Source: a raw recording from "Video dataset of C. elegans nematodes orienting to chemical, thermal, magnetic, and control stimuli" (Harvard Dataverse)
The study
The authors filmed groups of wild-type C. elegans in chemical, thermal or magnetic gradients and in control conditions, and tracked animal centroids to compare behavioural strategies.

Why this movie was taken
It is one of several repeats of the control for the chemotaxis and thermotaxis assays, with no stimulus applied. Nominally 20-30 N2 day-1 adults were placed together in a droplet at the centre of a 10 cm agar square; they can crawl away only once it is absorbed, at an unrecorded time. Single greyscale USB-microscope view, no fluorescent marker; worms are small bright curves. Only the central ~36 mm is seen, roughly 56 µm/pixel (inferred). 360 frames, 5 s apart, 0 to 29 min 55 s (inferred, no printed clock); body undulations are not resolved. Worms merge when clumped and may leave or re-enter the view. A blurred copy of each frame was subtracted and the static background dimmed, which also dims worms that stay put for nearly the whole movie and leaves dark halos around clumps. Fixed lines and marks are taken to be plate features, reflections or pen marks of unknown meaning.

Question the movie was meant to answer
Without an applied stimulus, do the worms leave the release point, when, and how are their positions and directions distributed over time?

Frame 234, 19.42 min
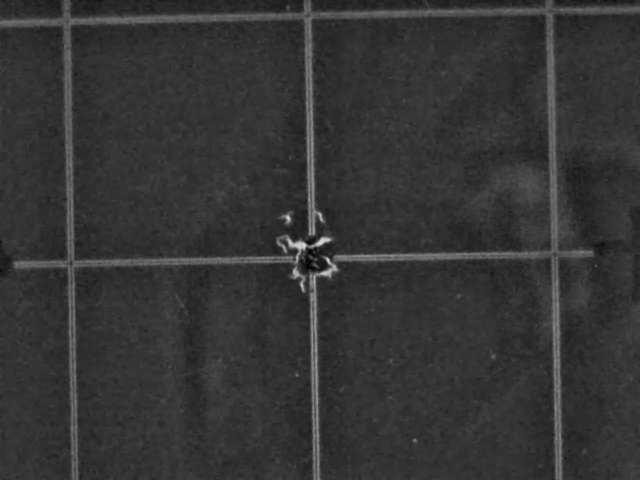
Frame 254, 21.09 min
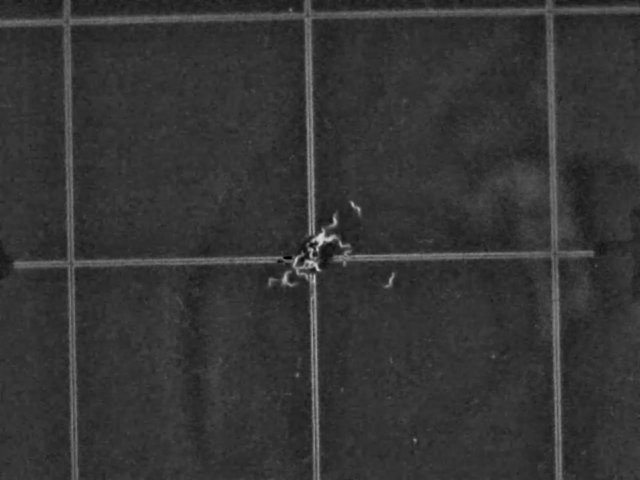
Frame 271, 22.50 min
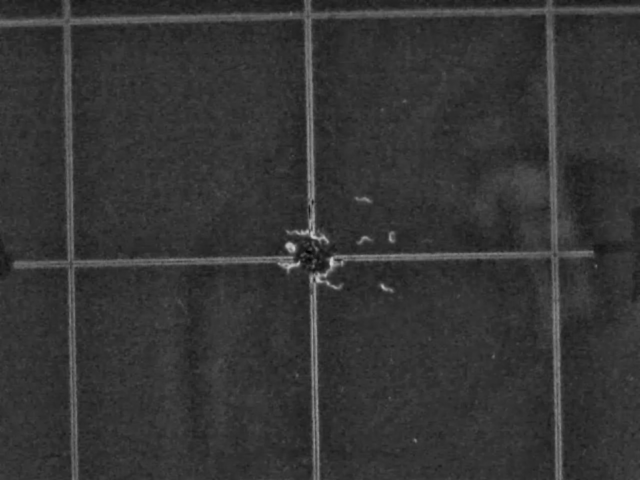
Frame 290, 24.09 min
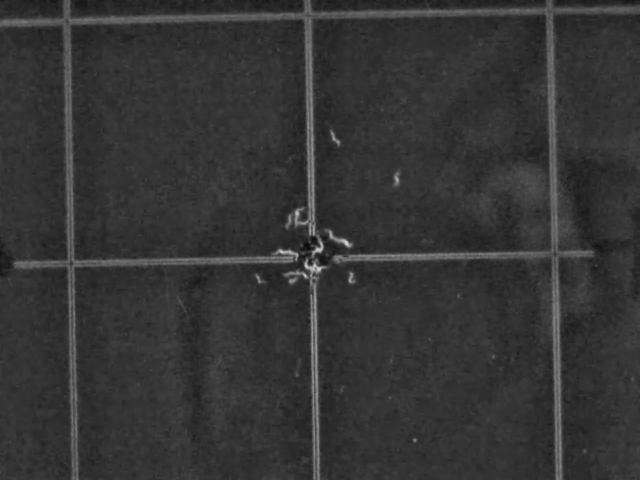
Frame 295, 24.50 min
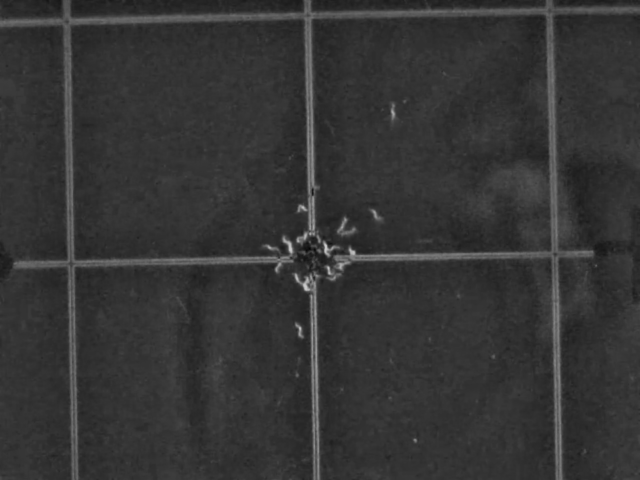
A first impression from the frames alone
Freed, fast worms stay crowded at the release point for over ten minutes. In the frames, no dense block re-forms after 19.42 min and separate worms crawl at about 0.2 mm/s. Yet at 29.92 min more than half of the visible worm material is still within about 2.5 mm. My summary reports that random walks built from the free worms' own steps would leave only a few per cent that close. By inference, something at the centre holds or recalls worms: moisture, contact, slower or more frequently turning behaviour there, or a worm-derived cue. N2 is usually described as solitary, so lasting crowding without food is not the default expectation. Caveats: that random walk used worms that had already escaped, and worms at the centre may have been freed late or have a different gait.

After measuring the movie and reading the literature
Released worms linger, then leave the drop site
After the tangle of worms loosened, many stayed within 2.5 mm of the drop site for minutes in all four no-stimulus movies, far longer than simple walk models predict, but we could not show whether contact, leftover liquid or a signal keeps them there.

Worms placed together in a drop did not scatter once their bright tangle broke up. In this control the solid core fades at about 18-20 min, and single, often touching worms are then seen around the site. In the last frame 13 of about 22 visible worm-equivalents are still within 2.5 mm. The observation is confirmed, with one correction: visible worm area keeps rising after 19.42 min, which suggests that worms were still unpacking.

The decisive test asked whether a walk that includes central worms reproduces the crowd. It came out against simple dispersal: in 4 of 4 no-stimulus movies the crowd six minutes after core fading was 0.59-1.08 of its starting size, against 0.04-0.08 from a walk with position-dependent steps. Something therefore retains worms. The models omit merged and overlapping animals, so contact, residual liquid and delayed unpacking remain the plainest causes; none was tested. Slower crawling by isolated worms near the site appears in 4 of 4 controls, though from few steps.

Recall of worms that had already left is not shown. They returned more often to the real centre than to virtual centres (37/111 vs 34/206), but with isolated worms only the difference is small and not significant (16/72 vs 30/181, p=0.37). That test is weak because many tracks are lost, so recall is not excluded. CTRL_2 shows an outbound turning excess, main does not.

The crowd's fate varies. CTRL_5 and TTX_6 almost empty. CTRL_2 holds its crowd for over ten minutes and then falls to about 5 worm-equivalents, as does CTRL_10. TTX_9 does not drain, and its core persists. Main is cut off during its decline. Distant worms turn less often as time passes in all four controls, as known for worms off food (PMC4358340), so escaped worms are an imperfect standard.

Processing could bias counts: overlapping worms hide one another, and background subtraction dims still worms. It cannot create the separate worms seen at the site.

The nearest known result is that N2 released in a drop onto food cluster transiently and then move outward (PMC6522220). What is left as new is a measured food-free residence, mainly useful as a warning that these 30-minute controls include a long, variable period before dispersal. The preprint could not be read; the record does not mention it.

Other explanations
(a) Recall to the site by a worm-derived cue or memory (about 12%). FOR: tracked outward crossers of 60 px returned inside 42 px before 100 px in 37/111 resolved cases vs 34/206 at virtual centres (p=0.001; crossings not independent), with the real rate higher in 6 of 6 movies. CTRL_2 outbound worms turned more than inbound at 45-80 px (20/59 vs 3/41), CTRL_10 in the same direction (8/83 vs 1/43). The CTRL_2 plateau and rebound fit return as well as unpacking. AGAINST: restricted to isolated worms, 16/72 vs 30/181 (p=0.37), though still 0.22 vs 0.17, with many lost tracks and low power. Main shows no outbound excess (8/43 vs 9/34). CTRL_5 and TTX_6 empty.

(b) Place-dependent turning (about 8%). All tracks: sharp turns near 0.5 inside 45 px in main, CTRL_2 and CTRL_5. Isolated steps: 3/20 in main, 4/22 in CTRL_2, 8/21 in CTRL_5, 5/56 in CTRL_10 at 25-45 px, so mostly contact or identity swaps. Even the uncleaned central statistics fail to hold the crowd.

(c) Residual liquid or surface damage, and (d) contact slowing between worms: not separable here; both are inside the best explanation.

(e) Image artefact alone (under 5%): separate worms are visible, but overlap affects the counts.

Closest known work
Nearest: PMC6522220 (opened, passages). N2 or npr-1 worms delivered in a liquid drop onto food; N2 form transient clusters, then move radially outwards; start time was set after worms had crawled out of the dried drop; density-dependent slowing and cluster-edge reversal are weaker in N2. Same: N2, drop release, transient crowding then dispersal. Differs: food present. Left as new: only a measured residence of N2 at a food-free release site in four controls.

PMC4358340 (opened, passages): off food, local search with many turns for about 15 min, then fewer. Same: falling turns. Differs: no crowd or droplet.

PMC12310198 (opened, passages): reorientation rate decays off food. Same: falling turns. Differs: no crowd.

PMC4759535 (opened, passages): adults avoid wetter agar and hypo-osmotic drops, with little response to buffer drops. Differs: tests avoidance, not release.

PMC5543152 (not opened; abstract): pheromone usually repels adult hermaphrodites.

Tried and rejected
My first conclusion, that this is simply staggered release with ordinary dispersal, was narrowed after a position-dependent walk failed in 4 of 4 controls. Mean radial velocity by starting radius gave an inward drift at 20-80 px, rejected because false links lean towards the denser centre. Return excess over virtual centres was not kept as proof, since it is not significant in isolated worms. Transit time across the site was no longer than across virtual discs, but most entries lost tracking (29 of 39 in main), so it is uninformative. Near-balanced crossings of 55 px in main (33 out, 30 in) include wiggles and linking errors. Thermal movies are not negative controls, as they also use droplets.

